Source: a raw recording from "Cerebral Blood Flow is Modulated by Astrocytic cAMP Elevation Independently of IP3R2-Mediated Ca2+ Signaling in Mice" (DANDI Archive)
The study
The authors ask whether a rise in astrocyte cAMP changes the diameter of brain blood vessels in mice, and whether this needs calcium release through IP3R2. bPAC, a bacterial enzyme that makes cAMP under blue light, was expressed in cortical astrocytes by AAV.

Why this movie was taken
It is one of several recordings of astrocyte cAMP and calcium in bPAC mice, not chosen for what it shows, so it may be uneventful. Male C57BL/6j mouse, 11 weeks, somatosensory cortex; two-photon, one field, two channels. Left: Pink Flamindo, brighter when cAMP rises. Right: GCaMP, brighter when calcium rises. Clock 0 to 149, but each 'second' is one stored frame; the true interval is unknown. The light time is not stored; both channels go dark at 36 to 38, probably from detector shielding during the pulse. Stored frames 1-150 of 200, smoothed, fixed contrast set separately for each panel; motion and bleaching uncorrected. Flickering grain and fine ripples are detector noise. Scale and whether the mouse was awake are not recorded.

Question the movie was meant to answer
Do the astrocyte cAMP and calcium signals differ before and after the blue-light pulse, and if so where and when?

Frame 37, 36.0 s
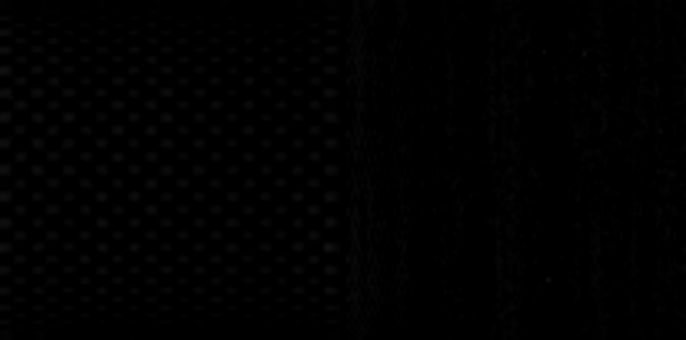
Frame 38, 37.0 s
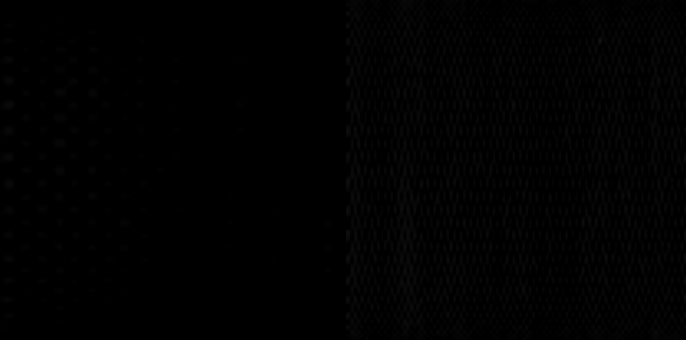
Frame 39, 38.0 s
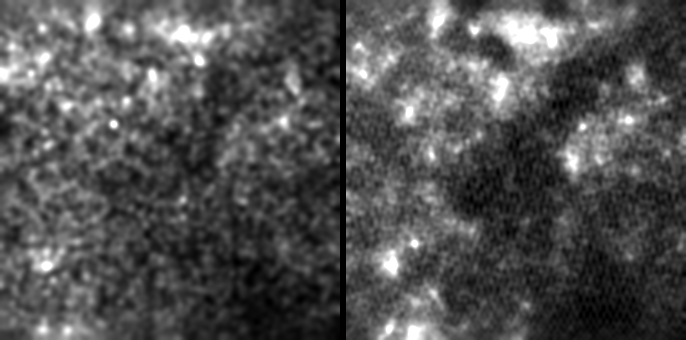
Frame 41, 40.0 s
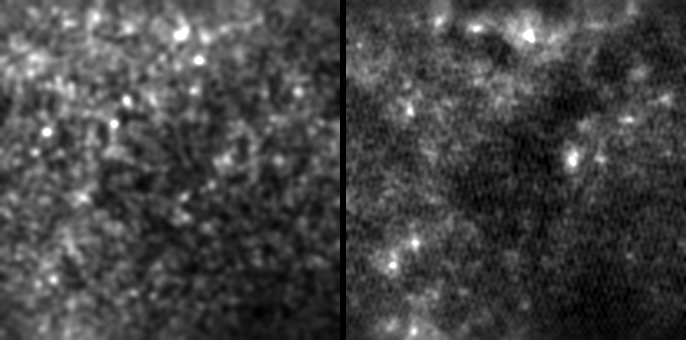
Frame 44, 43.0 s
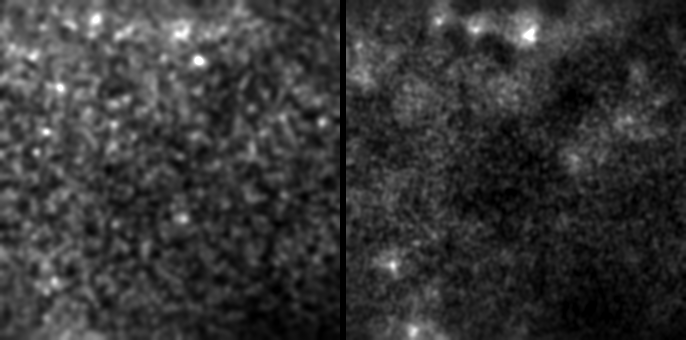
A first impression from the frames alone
Compact sites that are faint at baseline become among the strongest and last to clear after the pulse. Frames: the site right of the dark band and the one inward of the lower-left pair are only faint haze at baseline, become three to five times brighter at clock 38, still brighten at 39, and stand out at 40 when most tissue has fallen. They fade by about 41 to 42 and do not clearly flare again. Inference: these compartments may have large releasable stores, high bPAC, dense IP3R2, or slow clearance. The site bordering the dark band could be an endfoot if the band is a vessel. Saturated sensor or a small depth change could also prolong apparent signal.

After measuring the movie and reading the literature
Same astrocyte spots stay bright longest after pulse
After a blue-light pulse to mouse cortex, astrocyte calcium rose almost everywhere for a few frames, and two small spots that were unremarkable beforehand stayed bright longer than most; both were again among the later spots in a second recording of the same place, though not in every way of measuring it the very last.

What could not be tested comes first: there is no vessel label, bPAC map, IP3R2 knockout or no-bPAC light control here, and about five frames of unknown spacing cover the event. The cause, and whether these spots are endfeet, stay open. One test came out against a general rule: in the other field recorded twice, the latest sites do not repeat.

What is seen: after the pulse, astrocyte calcium in this field is 2.26 times baseline in the first lit frame and nearly back four frames later. Both sites named by the first reader are real, 2 of 2. The one bordering the dark band reaches 3.8 times its baseline and the one inward of the lower-left pair 5.6 times. They rank 14th and 31st of 55 sites at rest, and first and second at frame 41, keeping 84% and 87% of their peak rise against a median of 34%. Movement is at most 0.4 px. The display ceiling clips both in frames 39 to 41, so the percentages are approximate; a more heavily clipped site keeps only 17%.

Three other small sites are as late. The dark-band site is late rather than slow: afterwards it falls at the usual rate, 11th of 19; the lower-left site is 4th of 19.

A second recording, rec_16130345, is the same field (baseline correlation 0.99). Over several choices of frames and sites, the lower-left site ranks 2 to 8 there and the dark-band site 3 to 13 of about 55. Agreement across all sites is 0.43 to 0.62, and 0.37 to 0.58 without these two. But dim places clear later in general, and allowing for baseline and peak leaves 0.16 to 0.34, with p from 0.007 to 0.13, five of eight below 0.05. This is one field and two pulses: suggestive of stable local timing, not proof.

The left panel cannot say whether cAMP is locally higher, because it follows calcium so closely that leak is likely. Arousal by the flash could also drive the transient; this is inference.

Nearest known is PMC7758506: endfoot hot spots with varied onset in awake mice. PMC4340203 shows endfoot signals outlasting cell bodies in epilepsy slices. What is left as new is only the partial recurrence in one bPAC field. The source paper was not available. Resizing, smoothing and the excerpt treat all frames alike and cannot make a site-specific delay; only the display ceiling could distort it. Next: faster imaging, many pulses, vessel dye, and a no-bPAC control.

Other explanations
1. Later peak rather than slower removal (about 60% for A; compatible with the best explanation). For: A then falls at the usual rate, 0.28, 11th of 19. Against: B keeps 0.54, 4th of 19.
2. Baseline rule only: dim-at-rest places, with no site-specific timing, look late in both recordings (about 25%). For: corrected match only 0.16-0.34, not always significant. Against: five of eight corrected tests below 0.05.
3. Display clipping (about 10% as main cause). For: A and B clip in frames 39-41. Against: more heavily clipped site (94,153) keeps 0.17; match holds in unclipped sites.
4. Movement or depth change (about 7%). Against: shift at most 0.4 px; change is local and repeats. Depth not excluded.
5. Sensor protein saturation (about 10%). Against: lateness unrelated to peak height (rho 0.05).
6. Detector recovery after shielding (about 3%). Against: spatial pattern; rec_16130341 is at normal brightness for several frames after the gap and rises later.
7. First reader's causes (large stores, high bPAC, dense IP3R2, slow clearance): untested. For the transient as a whole, arousal by the visible flash is equally open (inference).

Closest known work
Nearest: PMC7758506 (opened). In awake mice, whisker stimulation triggers discrete calcium hot spots within endfeet; compartments differ and onset ranges from under 1 s to over 8 s. Same: compact sites with different timing. Differs: sensory stimulus, labelled vessels; no test of recurring late sites in the passages read. Left as new: partial recurrence of late sites across two pulses in one bPAC field.
PMC4340203 (opened): endfoot calcium outlasts cell-body calcium after kainate in hippocampal slices (duration 26.3 in kainate endfeet, 14.8 in control endfeet), read as reduced clearance. Differs: epilepsy slice model, identified endfeet.
PMC10487464 (opened): 1 s blue light on Opto-alpha1AR astrocytes reliably raises endfoot calcium. Differs: Gq actuator; no site-by-site clearing in the passages read.
PMC6981284 (opened): startle and brief noradrenaline release drive astrocyte calcium with little cAMP.
PMC5544736 (opened): Pink Flamindo with bPAC in HeLa cells, with a green calcium indicator in MIN6 cells, and in cortical astrocytes in vivo.
PMC4632942 (search abstract only): spot-like astrocyte calcium patterns in visual cortex.

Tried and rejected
- Movement: shifts at most 0.4 px.
- Clipping: unclipped subset, and a clipped site that clears fast; clipping in frame 41 found on recheck.
- Detector gain at the pulse: spatial pattern; delayed transient in rec_16130341.
- Peak height as the cause: rho 0.05.
- Baseline as a confound: NOT rejected.
- Choice of late frames, and choosing sites from the other recording: result kept in direction, strength varies.
- Local cAMP from the left panel: Pink Flamindo rises at the same spots and frames as GCaMP (site r 0.78, 0.69, 0.50 in frames 39-41) and in a small pre-pulse calcium event near frame 20, so green leak is likely; no sustained rise by frames 50-70.
- Female pair as second test of repeat: negative.
- Preparation of the film: contrast and gamma were undone; spatial smoothing and resizing merge close spots but act alike on every frame, so cannot create a site-specific delay. No projection or averaging over time is stated; the excerpt (150 of 200 stored frames) contains the whole transient. Fixed display ceiling is the one step that could distort it.

